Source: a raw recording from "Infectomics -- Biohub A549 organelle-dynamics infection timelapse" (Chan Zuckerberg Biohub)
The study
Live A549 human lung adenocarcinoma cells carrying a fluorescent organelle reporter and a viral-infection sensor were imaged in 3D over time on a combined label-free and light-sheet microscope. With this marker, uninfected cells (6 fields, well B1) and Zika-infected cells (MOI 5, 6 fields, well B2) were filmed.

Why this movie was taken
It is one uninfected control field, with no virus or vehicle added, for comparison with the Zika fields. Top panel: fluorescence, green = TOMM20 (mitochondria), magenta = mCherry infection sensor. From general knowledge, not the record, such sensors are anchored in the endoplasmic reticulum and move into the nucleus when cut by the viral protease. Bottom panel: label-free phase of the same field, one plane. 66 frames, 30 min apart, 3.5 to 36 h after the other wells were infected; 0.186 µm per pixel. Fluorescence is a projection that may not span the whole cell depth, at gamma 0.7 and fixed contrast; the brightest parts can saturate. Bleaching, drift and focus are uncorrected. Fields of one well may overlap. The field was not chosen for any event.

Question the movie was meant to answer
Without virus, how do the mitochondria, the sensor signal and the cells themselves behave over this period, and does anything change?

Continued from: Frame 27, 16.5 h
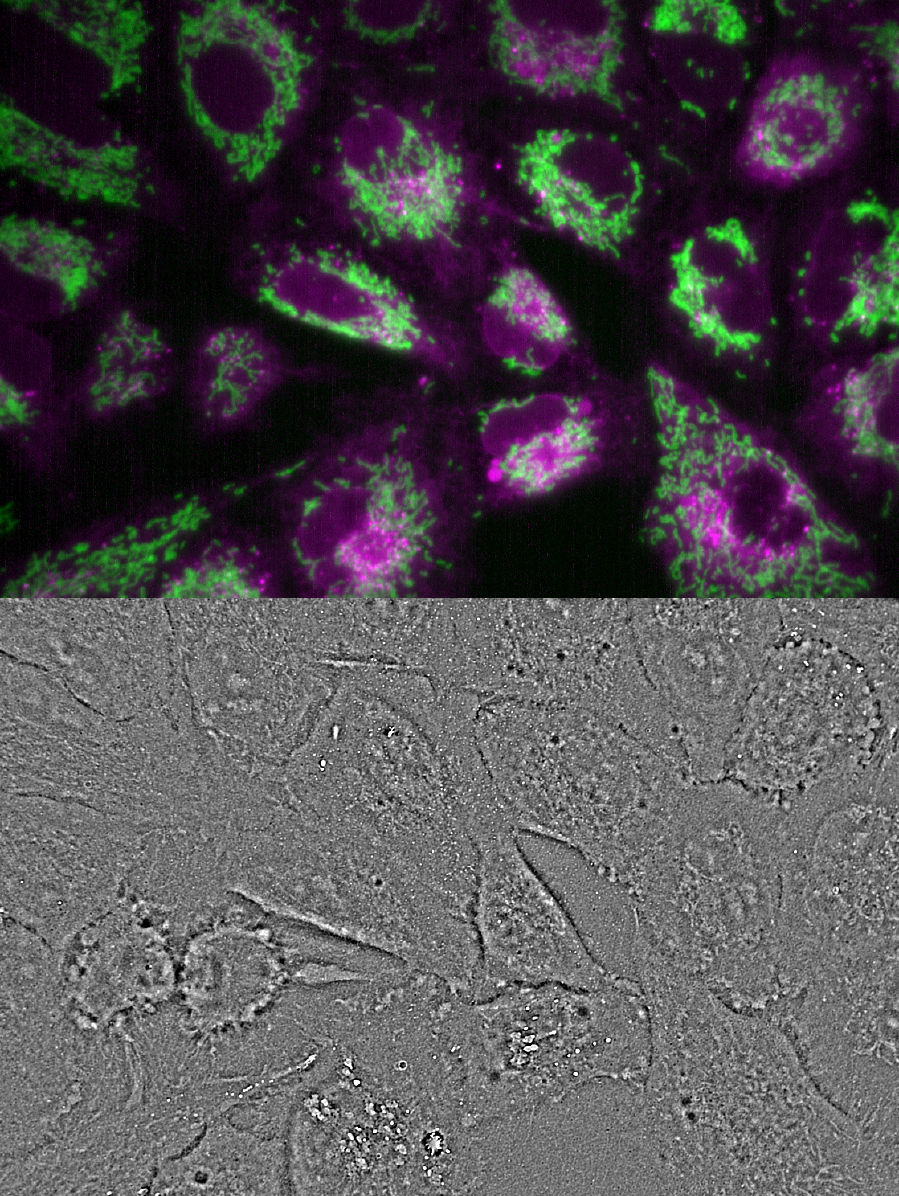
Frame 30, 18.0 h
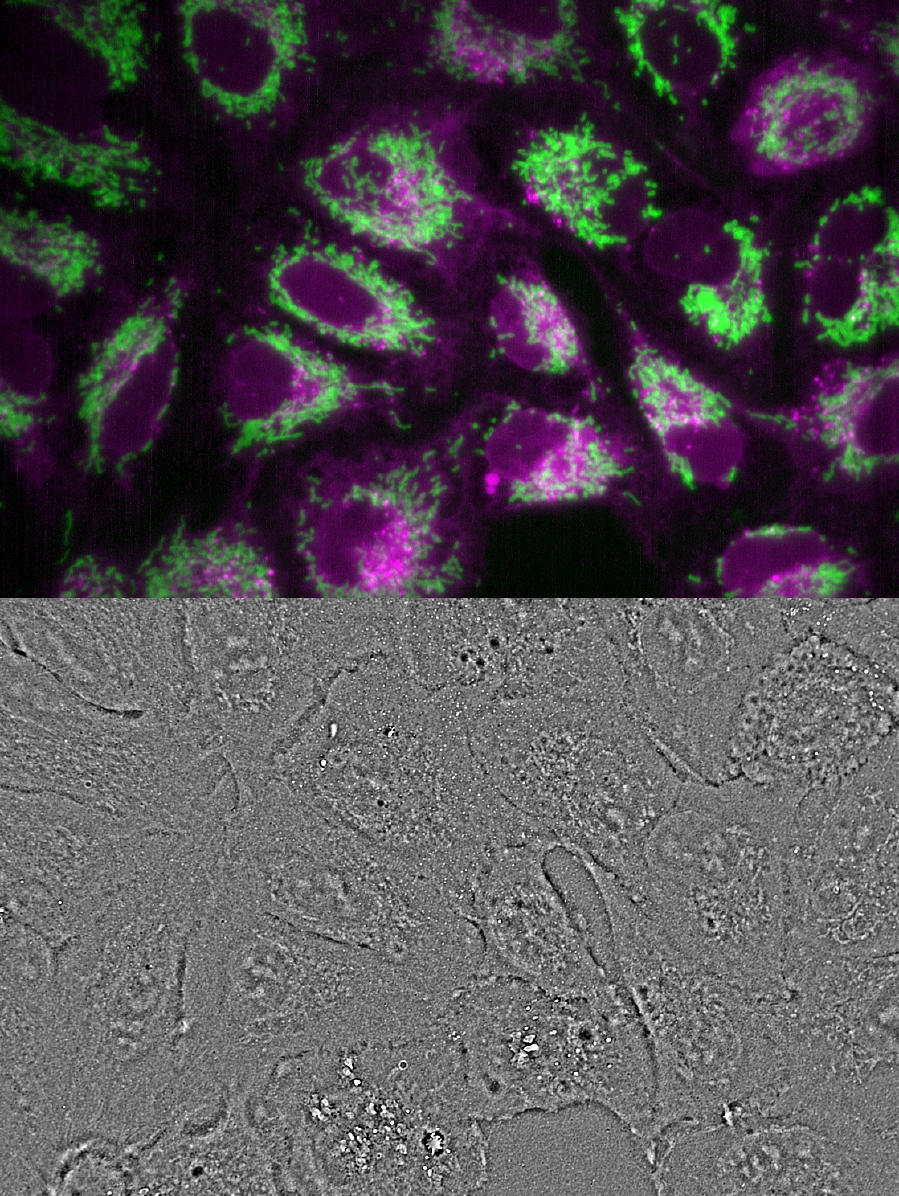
The lower right-hand cell was indeed in early mitosis: by 17.0 h it is a blebbing, two-lobed body with short peripheral mitochondria, and by 17.5 h two flat daughters. Its ragged dark nuclear region at 16.5 h was probably condensing chromatin; both daughter nuclei hold diffuse sensor by 18.0 h, again consistent with re-import of a free pool. In the lower-left corner a long, flat cell with stretched mitochondria at 17.0 h draws in, and at 18.0 h a small rounded body with short TOMM20 pieces lies there, probably one daughter of a division mostly outside the field.

The lower-left daughters spread by 17.0 h and send long, straight TOMM20 tubules outward. By 18.0 h most tubules lie in denser networks beside the nuclei. Mitochondria probably extend along microtubules during spreading, then regather. These daughters re-cover most of the substrate exposed by division, and the upper gap shrinks to a slit.

One sister in the right-hand group shifts its mitochondria from around its nucleus into a compact cluster on one side, without dividing. In an undivided upper cell an oval outline at 17.0-17.5 h encloses the nucleus and adjoining mitochondria, then fades by 18.0 h. It probably marks the thick perinuclear part of the cell briefly standing taller or coming into focus; a circular dorsal ruffle is possible but not needed.

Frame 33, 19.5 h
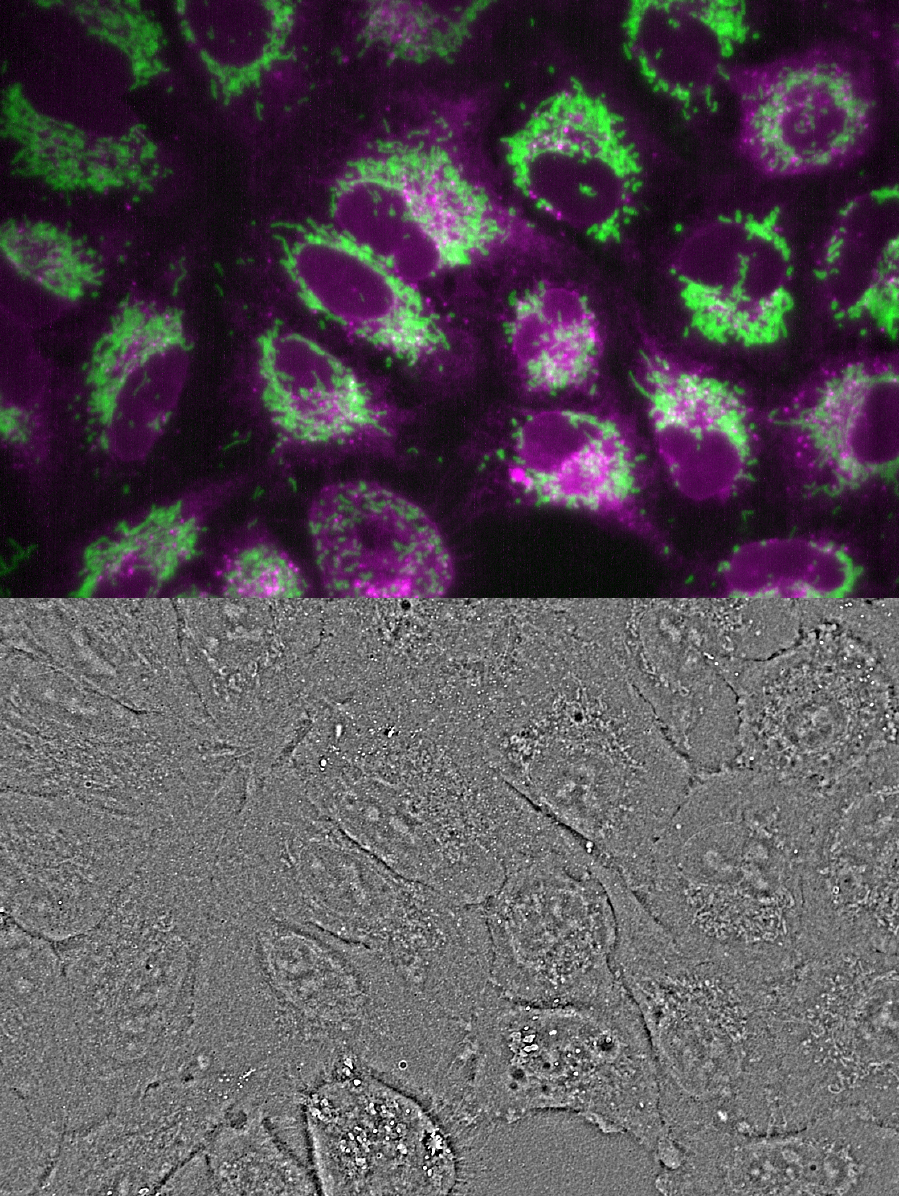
The left-hand and right-hand groups complete closure of the upper gap. The bare slit narrows by 18.5 h, and by 19.0 h diffuse sensor-containing cytoplasm bridges it, leaving only a cell border that at 19.5 h looks partly overlapped. The lower gap stays open behind a concave edge; actin cables under tension hold such edges in other epithelia, though none is labelled here.

Division continues at the lower border. In the lower-left corner a cell rounds with short TOMM20 pieces at 18.5 h, is two round bodies separated by a cleft at 19.0 h, and its visible daughters are spreading by 19.5 h. Nearby, the cell with the bright juxtanuclear sensor cluster is probably entering mitosis: still spread with radiating mitochondria at 19.0 h, it stands on retraction fibres by 19.5 h, with short TOMM20 pieces scattered across the former nuclear zone. Its division is not yet visible, so stress-driven retraction remains possible.

The sister with the compact mitochondrial cluster reopens it into a broad crescent beneath its nucleus, so that clustering was reversible, not damage. In its upper neighbour the nucleus and mitochondria also change places, probably by motor-driven repositioning. Interphase nuclear sensor shows no clear rise.

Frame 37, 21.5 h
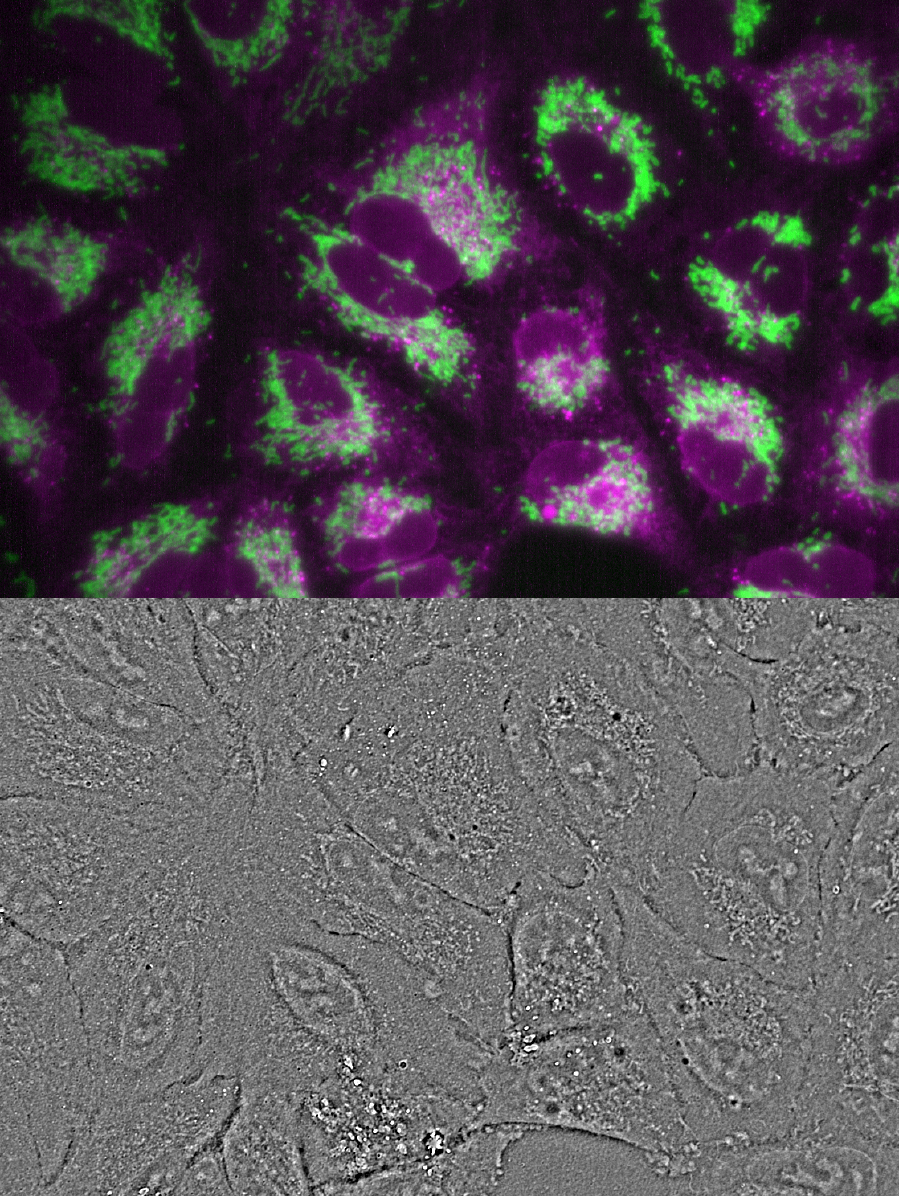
The cell at the lower border with the bright juxtanuclear sensor cluster completes division, settling the doubt about stress-driven retraction. It blebs vigorously at 20.0 h, and by 20.5 h two daughters have flattened with their nuclei facing each other. The upper daughter draws its mitochondria and sensor puncta together on the side away from its sister, its nucleus enlarges by 21.5 h, and diffuse sensor refills it, as in earlier divisions. Spread daughter cytoplasm now meets the left side of the lower gap, but the gap stays open.

Where the upper gap closed, the refractile border fades from 20.5 h and is largely gone by 21.5 h, so the cells have probably flattened against each other and the closure holds.

The upper sister from the 15.5 h division moves its mitochondria from over its nucleus into a cluster below it by 20.5 h. Its nuclear sensor looks clearer mainly because it is uncovered, so I would not call this sensor activation. Elsewhere, interphase networks rearrange but do not fragment lastingly.

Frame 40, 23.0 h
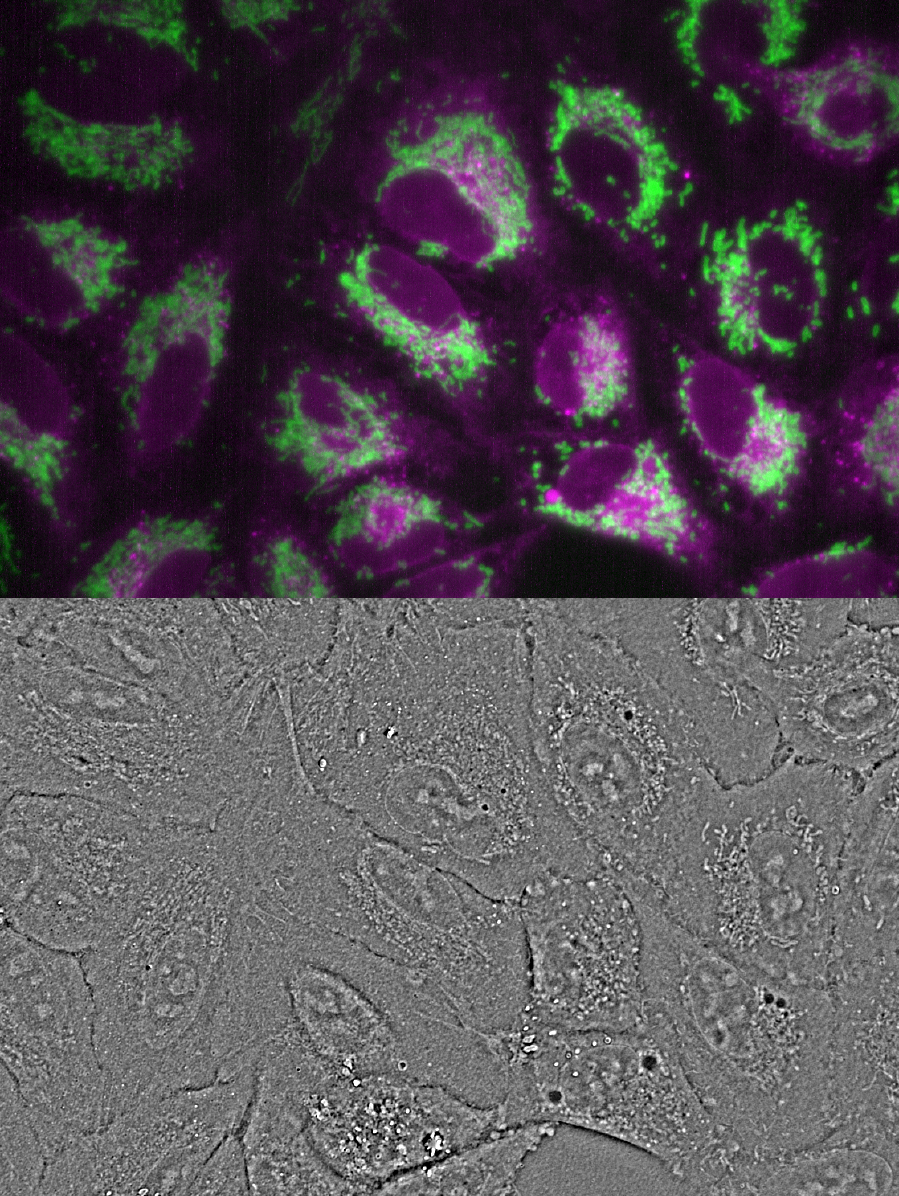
The cells spend this interval in interphase, reorganising rather than dividing; no cell rounds up. In the upper sister from the 15.5 h division, mitochondria and sensor puncta swing together from below the nucleus to one side by 22.5 h. In the neighbouring lower right-hand cell they pass from above the nucleus to its side as the nucleus shifts upward. Because the networks stay dense and move as a unit with the puncta, the microtubule-centred perinuclear cytoplasm is probably being repositioned, perhaps with its centrosome, which is unlabelled.

In the lower sister, the large sensor body stays at the nucleus's far side and coincides, within about half a micrometre, with a dark, round body in phase; the two already coincided at 19.5 and 21.0 h and move together. This fits a large endolysosomal compartment, although a second such body in the same cell lacks bright sensor.

The cell at right with a mitochondrial crescent now has a ring of short rods around its nucleus, but nucleoli remain visible, so mitosis has not clearly begun. Nuclear sensor shows no clear rise, and the lower gap persists.

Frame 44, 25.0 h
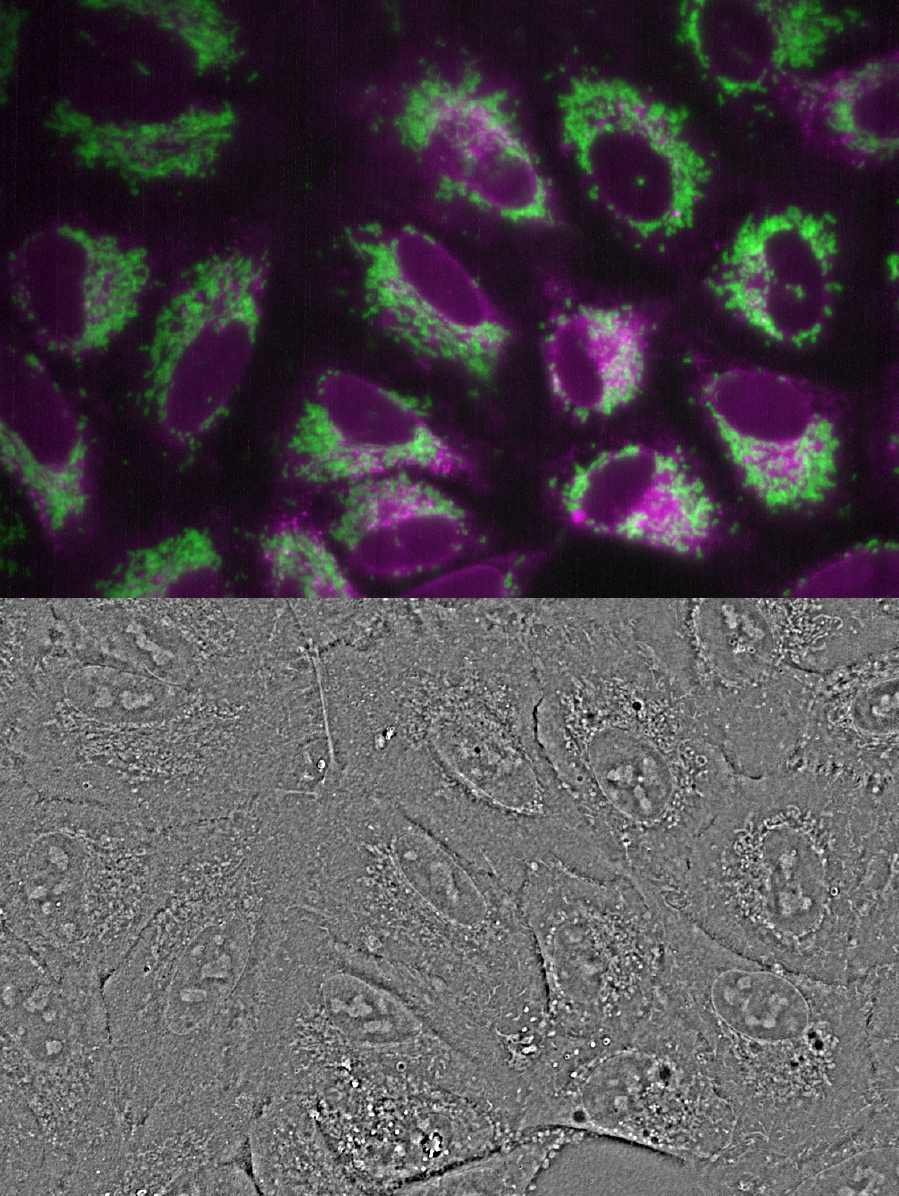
The cells remain in interphase, and several reposition the nucleus relative to the cytoplasm around it. In the large upper cell, mitochondria and sensor puncta start on one side of the nucleus, overlie it by 24.5 h and lie on its opposite side by 25.0 h. Its nucleus has shifted in phase and keeps its nucleoli, so it probably slid beneath them, driven by microtubule motors or actin. The lower right-hand cell turns faster: its nucleus swings crosswise by 23.5-24.0 h while mitochondria and dark vacuoles settle below, again moving together.

Two cells near the lower border uncover their nuclei as mitochondria shift aside, so their clearer nuclear sensor is not evidence of activation. TOMM20 and sensor dim together over these hours, as they do in other fields filmed in parallel, so the fading is optical rather than loss of either protein.

The right-hand cell keeps its mitochondrial ring and nucleoli without rounding, so the ring was an interphase arrangement. In the lower sister, sensor body and dark phase body still coincide, now over at least five hours, strengthening the endolysosomal reading. The lower gap persists behind its concave edge.

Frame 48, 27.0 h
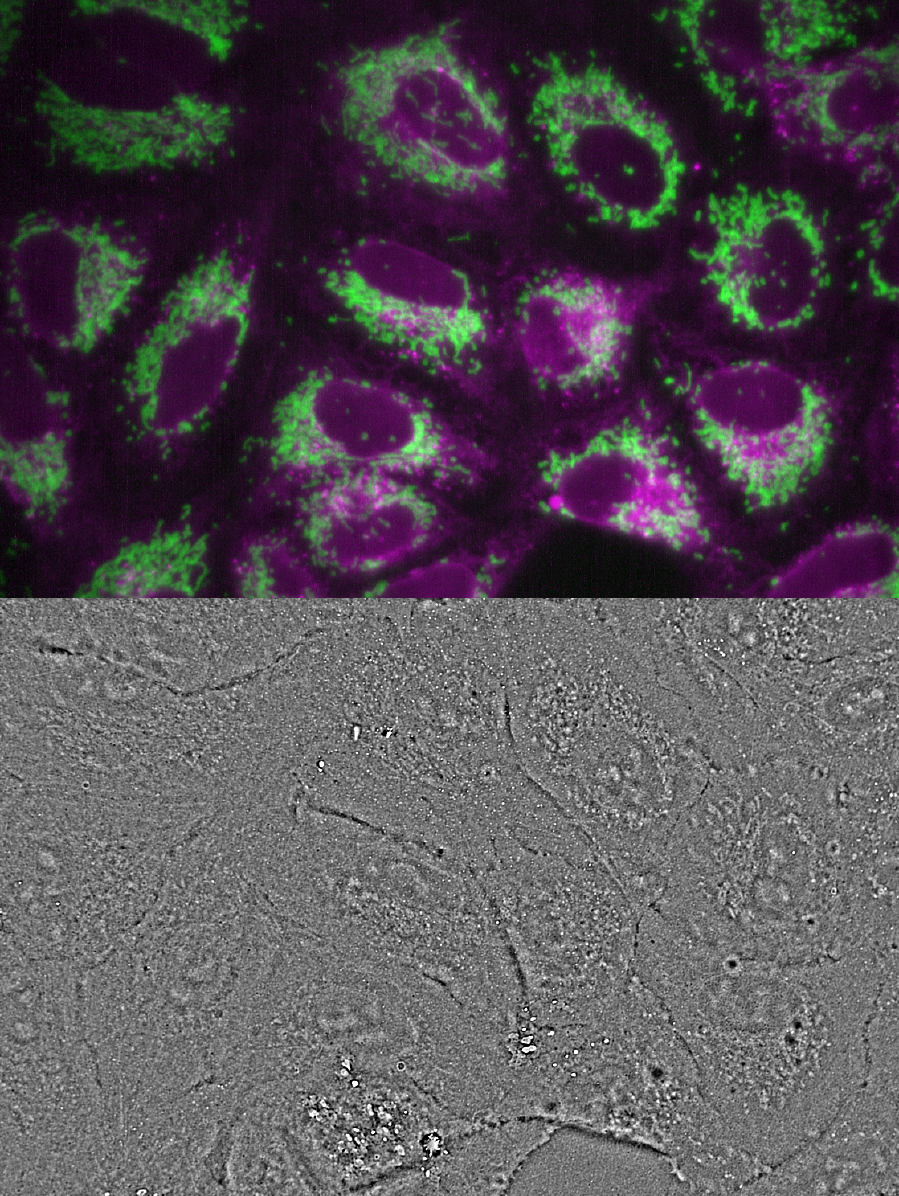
The cells stay in interphase, and the quiet period that followed the burst of divisions now lasts about six hours. They keep turning their nuclei relative to the surrounding cytoplasm. In the central cell below the closed upper gap, the nucleus swings from steep to nearly crosswise, with mitochondria settling beneath it. In the small cell beside it, mitochondria and sensor puncta move over the upper side of the nucleus by 26.0 h, then return to its flank by 27.0 h. Such reversals suggest fluctuating motor or actin forces rather than a lasting change of polarity.

TOMM20 tubules and short rods look more separate by 26.5-27.0 h, and fine sensor puncta become clearer in the lamellae. Nucleoli blur in phase at the same time, and fields filmed in parallel brighten over the same hours, so a focal shift, probably toward the basal side, explains this better than mitochondrial fission or sensor release. The dark phase body in the lower sister also blurs, but remains within about 1 µm of the sensor body.

Nuclear sensor shows no consistent rise, and the lower gap remains open.

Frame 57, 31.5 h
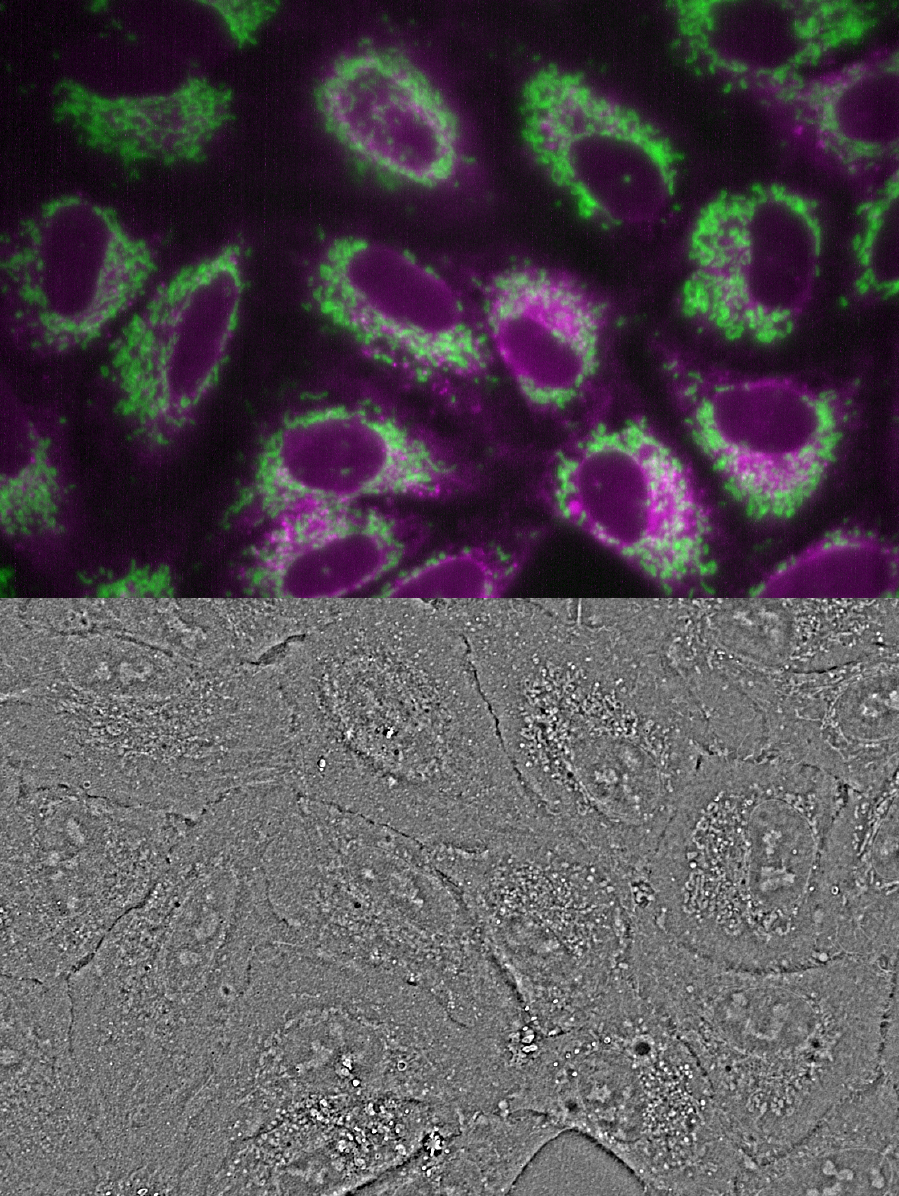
The cells stay in interphase, and with no new daughter pairs the quiet spell since the last visible cleavage reaches about 11 h. Because most divided between 10 and 20 h, daughters still progressing toward their next mitosis could explain this without arrest; crowding may contribute.

The lower sister beside the lower gap turns its nucleus from crosswise to steep, mostly between 29.5 and 30.5 h, as its edge moves into the gap. The broad concave front becomes a narrower notch, so the gap shrinks without closing. The nucleus may be aligning with the changing edge through actin or microtubule forces. Its large sensor body stays beside the nucleus.

In the small neighbouring cell, mitochondria and puncta move together from flank to above the nucleus. The two upper right cells replace mitochondrial rings with one-sided crescents, again without rounding.

By 31.5 h nucleoli sharpen while lamellar puncta blur, supporting the earlier focal explanation. Nuclear sensor shows no consistent rise.

